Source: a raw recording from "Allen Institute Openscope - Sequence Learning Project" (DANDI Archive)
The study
Head-fixed mice on a running wheel passively watch three 2 s greyscale natural movie clips (A, B, C) while two-photon calcium imaging covers four visual cortical areas at two depths each. Random-order sessions come before and after training sessions with the fixed order A-B-C. The study asks whether cortical neurons come to predict a learned sequence.

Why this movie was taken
It is one of many routine recordings, not chosen for what it shows, and may be uneventful. It is an excerpt about 21 min into a training session (repeats 207-217 of 500; no earlier training session on record). Awake male mouse 703100, 135 days old, Cux2-CreERT2;Camk2a-tTA;Ai93(TITL-GCaMP6f); V1, 183 µm deep. GCaMP6f in upper-layer excitatory neurons brightens when a cell fires. Left: fluorescence. Right: same field as dF/F against each pixel's median in this clip, 0% black to +30% white; flickering speckle is noise. 161 frames over 0-59.58 s, about 0.37 s apart, each averaging 4 raw frames, so fast events are blurred; motion-corrected and smoothed. Pixels 1.2 µm. Clips run back to back: A starts at -1.2 s and every 6 s after, B at 0.8 s, C at 2.8 s, likewise. Mean running speed per 3 s is 10-20 cm/s.

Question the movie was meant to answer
Which cells, if any, change in brightness, when, and is there any consistent relation to the clips or to running?

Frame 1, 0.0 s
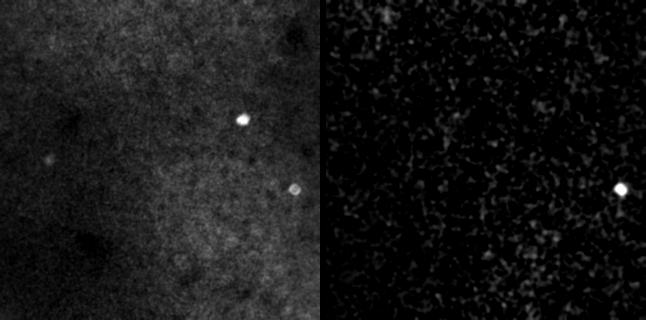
This is upper layer 2/3 of mouse primary visual cortex, where excitatory pyramidal neurons combine thalamic and layer 4 visual input with recurrent and feedback signals. When one of these neurons spikes, calcium enters through voltage-gated channels and GCaMP6f brightens, then fades over several hundred milliseconds, so each frame reports recent firing rather than single spikes. In other work, layer 2/3 firing is sparse and selective, and running often raises its gain. The experiment asks whether repeating A-B-C leads cells to respond to, or anticipate, particular clips.

Clip A has been on for 1.2 s, and the population is mostly quiet. One neuron stands far above its own median in dF/F, so it is firing now or has just fired; its ring shape fits a cytoplasmic indicator kept out of the nucleus. The brightest cell, with a filled body, shows no comparable rise, so its brightness is near its usual level in this clip. It may have high expression, nuclear indicator or sustained activity. A third, dim cell is also near baseline. The diffuse glow is probably neuropil and out-of-focus cells, and the dark gaps probably include vessels. One active cell during A does not yet establish a preference for A.

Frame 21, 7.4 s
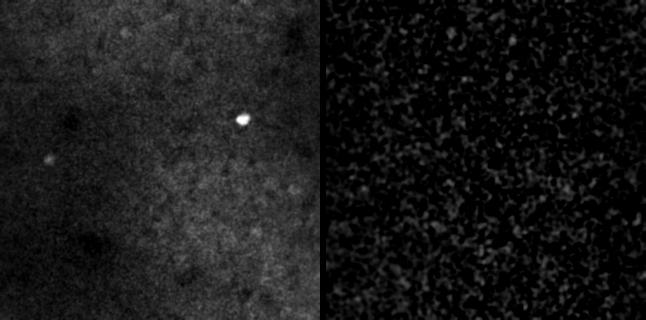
The population fires sparsely, with brief activity passing between different neurons. The ring-shaped neuron has returned to near baseline by 1.1 s, as expected when firing stops and calcium is pumped out or buffered. A soma at the lower-right border is then strongly active early in clip B, and an upper-left cell fires at 1.9 s, 1.1 s into B. From 3.7 to 4.5 s, during C, another strong signal sits about one cell body from the border soma while the other cells keep their positions, so this is probably a neighbour, and its plateau suggests repeated spiking. A cell left of centre peaks at 3.4 s and fades. By 4.8 s only weak, scattered rises remain.

During the next A, an upper-right cell fires at 5.2 s and a cell near the top at 6.7 s, 1.9 s into the clip. The ring cell, active 1.2 s into the previous A, stays at baseline throughout this one, so it does not respond on every repeat. The border cell is likewise quiet so far in the next B. The brightest cell stays steady, which favours high expression or nuclear filling over varying activity.

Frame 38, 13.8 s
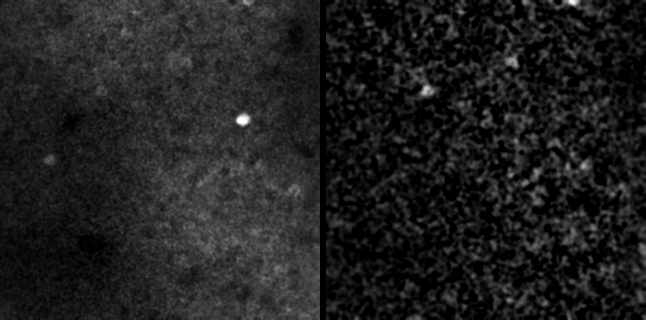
The population keeps passing brief activity between neurons, but late in this A two neighbours about 30 µm apart fire together. A triangular cell below the brightest cell fires strongly from 12.3 s, 1.5 s into A, and a ring-shaped cell beside it joins at 12.7 s for a single frame. The triangular cell is still high at 13.0 s and keeps a faint rise at 13.8 s, so it probably spiked for longer. Its firing began before B, so a late feature of A, recurrent input, an arousal-linked drive or anticipation could explain it; one coincidence cannot separate these.

Other cells fire too: one near the top at the end of B, a top-border cell and two left-hand cells in mid-C, and a few early in A. The lower-right border is strongly active at 13.0 s, 0.2 s into B, close to the clip time of its burst at 1.1 s, although it was silent in the B between. In the present B, a top-border cell and two dimmer cells have risen that stayed quiet in the previous B. The diffuse signal, probably neuropil, crests about 1 s into both Bs, so the local network may follow the clip even while single cells vary. The brightest cell stays steady.

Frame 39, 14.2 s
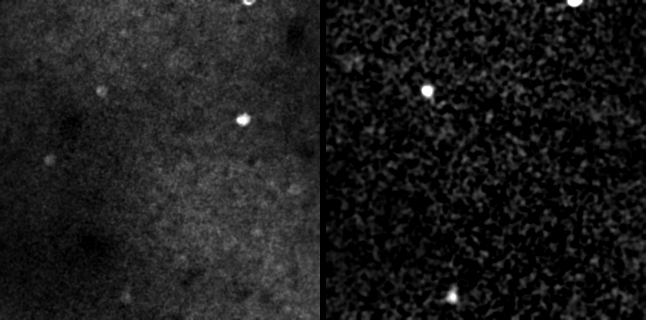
Three widely separated neurons are now active together 1.4 s into B, two of them building on activity already present. The top-border cell and the dimmer upper-left cell both rise well above their 13.8 s levels, and each also brightens in raw fluorescence. GCaMP6f usually peaks within about 100 ms of a spike, so growth across frames probably means further spikes rather than slow indicator. A burst starting late in the previous averaged frame could look the same. A third cell near the bottom edge has risen from baseline.

Meanwhile the other dim cell that was up at 13.8 s and the triangular cell have fallen back into the noise, as has a weak, diffuse rise on the lower right, perhaps neuropil. This opposite behaviour argues against a uniform arousal or running gain as the only cause. The three cells could share a feature of B or overlap by chance; the next B will test this. The brightest cell stays steady.

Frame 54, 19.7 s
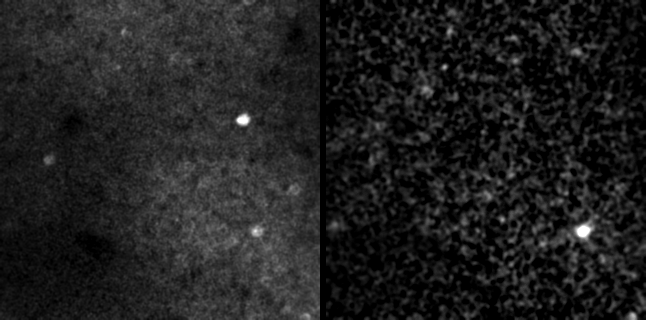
The trio in B clears its calcium and other neurons take turns, several of them at clip times where they fired before. All three cells are near baseline by 14.9 s. At 19.7 s, 0.9 s into the next B, the top-border and bottom-edge cells are quiet and the upper-left cell shows only a faint rise. That is one frame earlier in the clip than the trio's peak, so it does not show that the response failed. Instead, one lower-right neuron fires strongly, its soma brightening in raw fluorescence too.

C is quiet at 16.0 s, but from 16.4 s, 1.6 s into the clip, it recruits several neurons, including a central one and a left-edge one that also fired 1.6 s into the previous C. Activity carries into A at 17.1 s, where an upper-left cell that fired early in the last A peaks and a cell to the upper right of the brightest rises; most have faded by 17.9 s. The late-A pair from 12.7 s stays silent. At 19.0-19.4 s the lower-right border cell bursts 0.2-0.6 s into B, its second early-B burst in a row. Visual drive at particular moments, with variable recruitment, fits this best; repeated drive alone would give it without anticipation.

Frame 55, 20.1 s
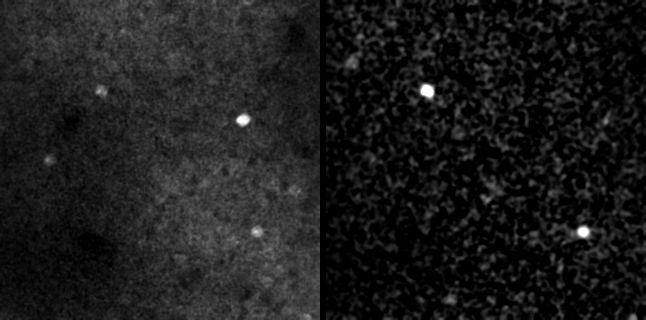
The upper-left neuron now fires strongly, 1.3 s into B, and this is good evidence for a repeatable clip response. Its faint rise at 19.7 s grows within one frame beyond the dF/F range, and its soma becomes distinct in raw fluorescence. It is the same cell that built up from 13.8 to 14.2 s, at nearly the same point in the previous B. Of that trio, this member has returned, while the top-border cell is still quiet and the bottom-edge cell rises only weakly. The upper-left cell is probably driven by a feature in this part of B, though two matches could be chance.

The lower-right neuron remains far above baseline but is slightly dimmer in raw fluorescence, consistent with reduced firing. Diffuse signal falls as the upper-left cell rises, so a uniform running or arousal gain is unlikely to explain its burst.

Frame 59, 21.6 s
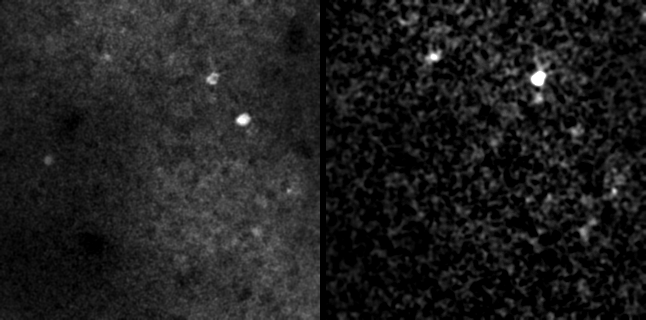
The upper-left neuron's burst ends with B, and firing passes to different neurons during C. Its signal is already falling at 20.5 s and is nearly gone by 20.9 s, as expected when spiking stops and GCaMP6f unbinds calcium. The top-border member of the 14.2 s trio now fires as well, at 20.5 s, 1.7 s into B, so two of the three have returned late in this B, one after the other. A cell near the top-right corner flares with it, and both are quiet in the next frame. The lower-right neuron stays high from 19.7 to 20.9 s, brightening again at the B-C boundary before falling by 21.2 s, which points to prolonged or renewed spiking.

At 21.6 s, 0.8 s into C, a ring-shaped neuron above the brightest cell jumps from baseline beyond the dF/F range. A short process leaving its soma also brightens, probably a proximal dendrite carrying calcium from the same firing. A different upper-left cell rises less, alongside a mild diffuse increase, perhaps neuropil. C may recruit both, but later repeats must test this.

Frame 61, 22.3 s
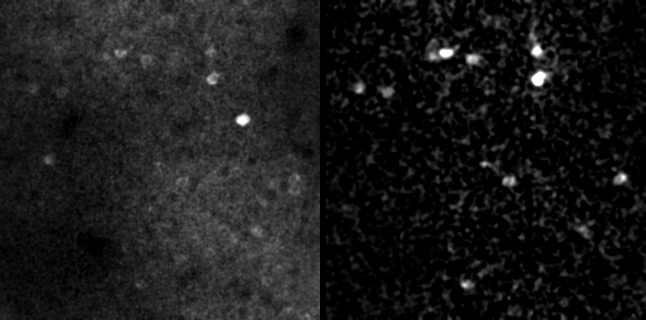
Midway through C, the population recruits a broader, mostly asynchronous group of neurons, probably through a strong stretch of the clip combined with recurrent input. The ring cell above the brightest cell stays beyond the dF/F range from 21.6 to 22.3 s, longer than one brief GCaMP6f transient, so it probably keeps firing. In the upper left, the cell active at 21.6 s fades by 22.3 s while its immediate neighbour flares at 22.0 s and stays high.

By 22.3 s another soma just above the ring cell fires strongly; it lies along the line of the process seen at 21.6 s, so that process's owner is less certain. Weaker rises appear in scattered cells. Three of these, near the left edge, in the upper left and at the centre, were also active 1.6 s into the previous C, so part of this group is re-recruited at nearly the same clip time. The ring cell was silent then, so drive from the clip is joined by variable recruitment.

Diffuse signal falls as these somata rise, arguing against a general gain increase. A small focus shift could sharpen some rings, but the brightest cell is steady.

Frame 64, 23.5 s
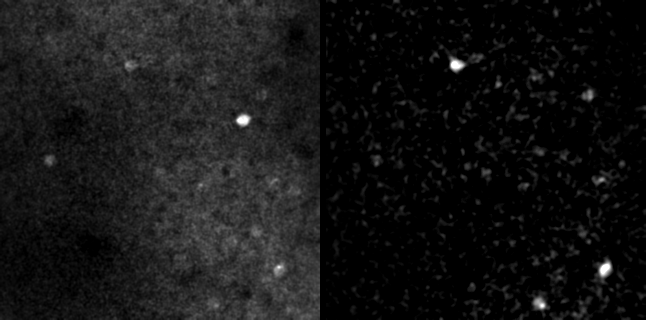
The C-driven group shuts down before the clip ends, and a smaller set of neurons takes over as A begins, two of them repeating their timing. The ring cell and the soma above it fall sharply by 22.7 s, 1.9 s into C, and the upper-left cells also fade. Their spiking has probably stopped and calcium is clearing, so this burst looks tied to mid-C rather than to anticipation of A.

A neuron just below the upper-left pair fires strongly at 23.1 s, 0.3 s into A, and stays high at 23.5 s with a short process visible, probably a proximal dendrite. The same cell fired 0.3-0.7 s into the previous A and weakly in the one before, so it is a good candidate for an early-A response. A cell to the upper right of the brightest was already rising at 22.7 s, peaks at 23.1 s and fades; it too rose 0.3 s into the previous A. Averaging may reach A's onset, so anticipation is not shown. Two lower neurons are strong by 23.5 s, one building since 23.1 s. This staggered timing argues against a single A-onset volley or a uniform running gain.

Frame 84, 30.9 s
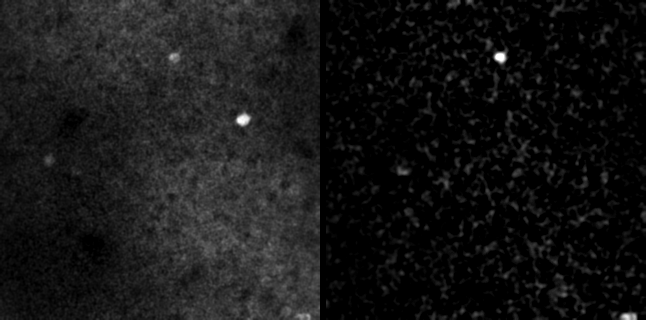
The network falls back into a sparse state, with isolated neurons firing instead of the broad group seen in the last C, while mean running speed drops from 19 to 10 cm/s; lower arousal could contribute. The A-onset cells are close to baseline by 24.6 s as calcium clears.

At 26.1 s, 1.3 s into B, the bottom-edge member of the 14.2 s trio fires strongly, and the top-border member follows at 26.4 s, its third late-B burst in a row. The upper-left member stays near baseline, so the trio is recruited in part. At 28.3 s, the clip time of the 22.3 s C group, only modest rises appear; one is the left-edge member of that group, while the ring cell is silent. An upper neuron bursts from 28.7 to 29.0 s, across the C-A boundary.

Another upper neuron is already active at 30.5 s, late in A, and stronger at 30.9 s, 0.1 s into B, alongside the lower-right border. Firing that starts before B fits a late-A feature, spontaneous activity or anticipation better than a response to B's onset; the same cell also rose across the previous-but-one A-B boundary. The brightest cell stays steady.

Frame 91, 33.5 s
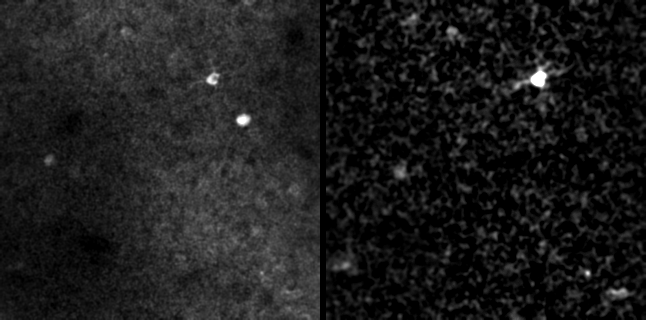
Early in B the network carries two bursts that then die out, late B recalls familiar cells, and C brings strong firing in the ring cell above the brightest cell. The upper neuron and lower-right border cell both strengthen at 31.3 s, so their spiking probably continued past B onset. The border cell has faded by 31.7 s and the upper neuron is nearly gone by 32.0 s, as calcium clears.

The top-border cell rises at 32.0 s, is beyond range at 32.4 s, 1.6 s into B, and has cleared by 33.1 s. It has now fired late in four successive Bs, so a late-B feature probably drives it, and repeated drive explains this without anticipation of C. The upper-left member of the 14.2 s trio rises moderately beside it, and a lower-right soma flares at the B-C boundary.

At 33.5 s, 0.7 s into C, the ring cell jumps from baseline beyond the dF/F range, with processes on opposite sides, probably proximal dendrites. It fired at almost this clip time at 21.6 s, again with a mild diffuse increase. This is suggestive of a C response, but its silence in the C between means it is not reliable.

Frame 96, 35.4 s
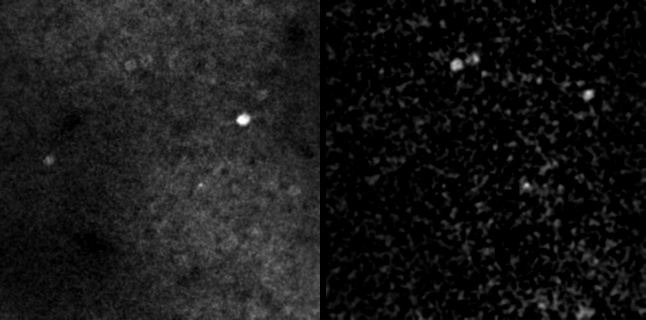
The ring cell above the brightest cell fired its main burst early in C and is now clearing calcium, while firing passes through other neurons into A. Its raw fluorescence falls steadily from 33.5 s and its rise is nearly gone by 35.4 s. This looks more like a large calcium load, perhaps with a few trailing spikes, than the sustained firing seen around 22.3 s. The soma above it does not join this time. With no ring-cell burst in the intervening C, its C response is at best intermittent.

Meanwhile an upper-left neuron that also fired in mid-C near 22 s peaks at 33.9 s, and a central one flares at 34.3 s, 1.5 s into C, the clip time at which the same cell was active at 16.4 and 22.3 s. The neuron to the upper right of the brightest cell then jumps at 35.0 s, 0.2 s into A. It is the cell that peaked at 23.1 s and rose near A's onset in the As before and after that, so a fast A-onset response is plausible. The upper-left cell seen early in previous As rises modestly with a neighbour as it fades, so firing remains staggered.

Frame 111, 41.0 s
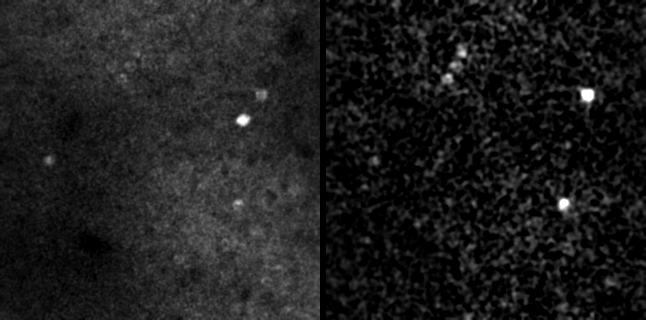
The network falls nearly silent, then regains sparse firing, and the upper-right neuron strengthens its link to A's onset. At 41.0 s, 0.2 s into A, this cell is beyond the dF/F range and bright in raw fluorescence. It has now risen within 0.3 s of A's onset in five successive As, weakly at 29.0 s and strongly at 35.0 s. It probably responds to the C-to-A transition or A's first frames, but averaging and visual latency leave late-C or anticipatory firing possible.

A lower neuron fires strongly with it, and three upper-left cells rise modestly, the middle one being the cell seen early in most recent As. These may be partial re-recruitment.

Before this, the top-border neuron fires 1.2-1.6 s into B for the fifth B in a row, with only a faint rise in the bottom-edge cell. A lower-right neuron fires early in C at 39.5 s. A central ring-shaped neuron bursts at 40.2 s, 1.4 s into C, and is quiet by 41.0 s; it is the cell that flared at that clip time at 34.3 s and in two earlier Cs. The ring cell above the brightest stays at baseline through this C, supporting intermittent recruitment.

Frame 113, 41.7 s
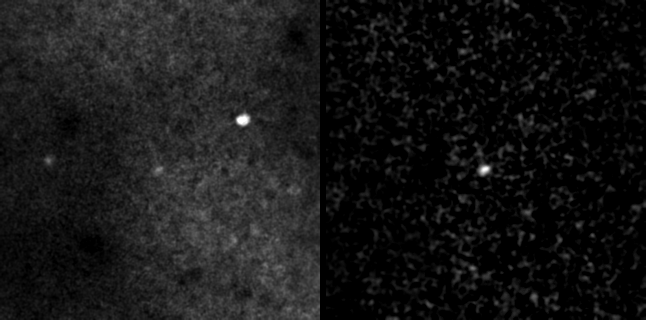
Early in A, firing passes from the upper-right neuron and its lower partner to an upper-left cluster, then to one central cell. The first two fall sharply by 41.3 s, 0.5 s into A, so their bursts were brief and calcium is already clearing.

Within the cluster, the middle cell strengthens, the top cell stays up, the lowest fades and a neighbour not active at 41.0 s rises, so the members differ in spike timing rather than firing as one unit. All are back in the noise by 41.7 s, suggesting only a few spikes each. The central neuron rises at 41.3 s and grows by 41.7 s, probably through continued spiking.

The middle cell has now been active 0.3-0.7 s into five of the last six As, and in the previous A it also rose as the upper-right cell faded. At 17.1 and 23.1 s the two overlapped more closely. Successive features of A's opening may drive different cells, perhaps shaped by recurrent input, but the order and membership vary. Neither anticipation nor a uniform running gain readily explains the middle cell, which fires after A has begun.

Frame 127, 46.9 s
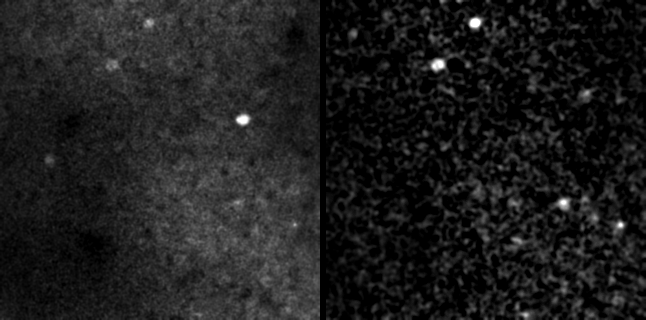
The network quiets after the central neuron's burst, then fires at several familiar points in the sequence. At 42.1 s, 1.3 s into A, the ring-shaped neuron from the first frame fires again, at nearly its original clip time. The lower-right border bursts at 43.2 s, 0.4 s into B. From 43.9 to 44.3 s, 1.1-1.5 s into B, the top-border and bottom-edge members of the 14.2 s trio are strongly active while the upper-left member stays silent. For the top-border cell this is the sixth successive late-B burst, so a late-B feature probably drives it. Both are quiet by 45.1 s, and C evokes only weak, diffuse rises at 46.2 s.

At 46.9 s, 0.1 s into A, two upper neurons and two lower-right neurons are active. The topmost was already rising at 46.5 s, and it also fired across a C-A boundary at 28.7 s, so its firing may begin late in C; averaging prevents a firm claim of anticipation. One lower-right neuron is the partner active at 41.0 s. The neuron to the upper right of the brightest cell rises modestly, near A's onset for a sixth consecutive cycle. A mild diffuse increase leaves arousal or shared input as possible contributors.

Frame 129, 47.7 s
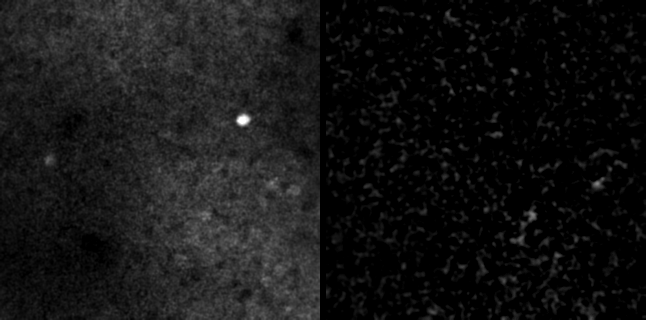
The volley at A's onset collapses within a second, and part of the order seen in the last A recurs. By 47.3 s, 0.5 s into A, the topmost neuron and both lower-right neurons have fallen close to baseline, so they probably fired only short bursts. The upper-left neuron is fading while its immediate neighbour rises modestly. That neighbour is the cell that also rose 0.5-0.6 s into the previous two As as the upper-right cell faded, so this step has now followed A's onset three times. A cell near the bottom-right corner flares weakly. All are quiet by 47.7 s.

The neuron to the upper right of the brightest cell fades rather than grows; it probably fired only a few spikes around the C-to-A boundary. No central neuron follows at 47.7 s, the clip time when one was strongest at 41.7 s, so the sequence is not fixed: some cells return at their usual time and others drop out.

Diffuse signal falls while faint lower-right rings become clearer with little dF/F rise, so lower neuropil activity or a slight focus shift may unmask those somata.

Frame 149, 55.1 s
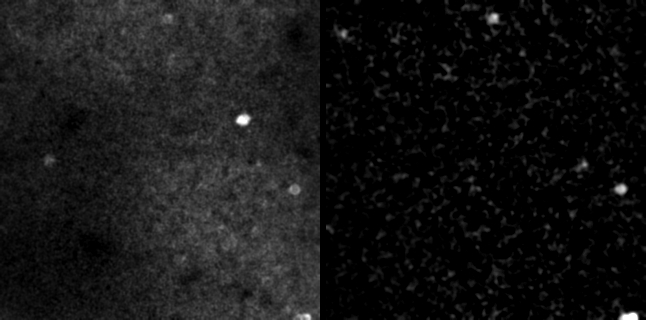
The network stays sparse, with familiar clip times recruiting some familiar cells and some new ones. At 49.2 s the lower-right border fires early in B again. At 50.3 s, 1.5 s into B, the usual top-border cell rises only moderately and the bottom-edge cell of 44.3 s is silent; another cell near the top and a different one on the bottom border fire instead. Late B therefore drives a group whose members change.

At 51.4 s, 0.6 s into C, a cell about 20 µm from the brightest one fires strongly, while the ring cell farther above stays at baseline. A left-of-centre cell joins, as it did at this clip time at 3.4 s, with one at the right; by 52.5 s only the left-of-centre cell keeps a weak rise. The upper-right neuron is silent as A begins, ending its run of six.

At 54.0 s, 1.2 s into A, the ring-shaped cell of the first frame fires, as at 42.1 s, and again at 54.7 s. The triangular cell fires at 54.4 s, near its clip time at 12.3 s, its partner rising faintly at 54.7 s. At 55.1 s a top cell and the border are active, both already up at 54.7 s. That may be late-A firing, though averaging may reach B's onset; the top cell is not the one active near 31 s.

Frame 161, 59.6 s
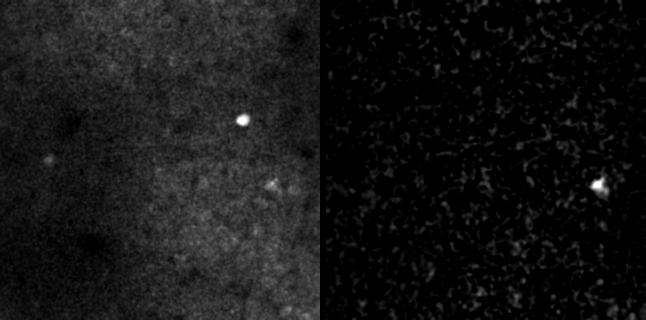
The population stays sparse to the end, with single neurons firing in turn, several at their usual clip times. By 55.9 s, 1.1 s into B, an upper-left neuron fires, as it did at this point in B at 1.9 s, along with a left-edge one, amid the diffuse rise that crests in this part of B. At 56.2 s the usual top-border cell bursts late in B again, with a modest rise in the upper-left member of the 14.2 s trio. Another cell near the top and a lower one are active at 56.6 s.

The ring cell shows no burst in this C, so it has bursted in only two of ten Cs. The lower-right border cell fires from 57.7 to 58.5 s, 0.9-1.7 s into C, as at 3.7-4.5 s, so this border signal has a second, less frequent time in C besides early B.

At 59.6 s, 0.8 s into A, one angular neuron fires alone. It lies about 30 µm from the triangular cell of 12.7 s, so it is a separate neuron.

Overall, many cells return at particular clip times without firing on every repeat. Repeated visual drive explains this; prediction is not demonstrated.

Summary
Layer 2/3 pyramidal neurons combine visual, recurrent and feedback input, and spiking admits calcium that brightens GCaMP6f. Here the population fires sparsely: one or a few neurons burst, usually clear their calcium within about a second, and others take over. Larger groups are brief: a trio in B at 14.2 s, a staggered mid-C group around 22.3 s and an A-onset volley at 46.9 s. Beneath this turnover the activity follows the clips. The diffuse signal, probably neuropil, moves by about 2% with each 6 s cycle, cresting at A's onset, about 1 s into B and in mid-C, and many single cells return at their own clip times with varying strength. In other work V1 neurons answer natural movies with sparse, well-timed but variable episodes of spiking (PMC8397750), and this movie fits that. Visual drive probably sets when a cell may fire, while recurrent input and internal state decide whether it does; the movie does not show that mechanism. The brightest neuron stays steady throughout.

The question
Scattered neurons clearly change, and several are tied to the clips, though none on every repeat. A top-border cell fires late in B in eight successive Bs from 14.2 s, weakly near 50 s. The lower-right border, probably two adjacent cells, fires early in eight of ten Bs. The cell to the upper right of the brightest rises near A's onset in six successive As (17.1-46.9 s), and an upper-left cell 0.3-0.7 s into six of nine complete As. A central cell fires 1.4-1.6 s into four Cs. The ring cell above the brightest bursts in C only at 21.6 and 33.5 s. Prediction is not shown: in this mouse's earlier random-order recording the diffuse signal also rises at A's onset and about 1 s into B, where order could not be learned. A few cells start firing before a clip boundary (12.3, 30.5 s), but late features of the current clip explain that equally well. Running is unresolved: in 3 s bins, faster running goes with more active cells (r about 0.6) and a brighter diffuse signal (r about 0.7), but this is one minute with a narrow speed range and three other recordings show no clear relation.

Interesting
1. The brightest neuron has a filled soma and no clear dF/F change. It may have indicator in its nucleus, impaired health, or steady firing; saturation could also hide transients. I am fairly sure of the steadiness, not the cause. Raw pixel values, a z-stack and later nuclear staining or targeted recording would help.

2. Two neurons about 30 µm apart, one triangular and one ring-shaped, fire late in A at 12.3-12.7 s and again, the ring one only faintly, at 54.4-54.7 s. The triangular cell starts first both times and is silent late in most other As. They may share a late-A feature gated by state. Confidence in the timing is good, in the cause low. Trial-to-trial correlations across all 500 repeats after neuropil subtraction would test it, followed by paired recordings.

3. The diffuse signal follows the clips more reliably than any single soma, in this movie, in a later session from the same mouse and in another mouse. It scales with local fluorescence, which favours indicator signal over uniform light leaking from the screen, though some leak cannot be excluded. Summed input from many cells and axons could average away the variability of individual neurons. Omitting an expected clip would separate visual drive from expectation, which other V1 work reports after multi-day sequence training (PMC10849505).

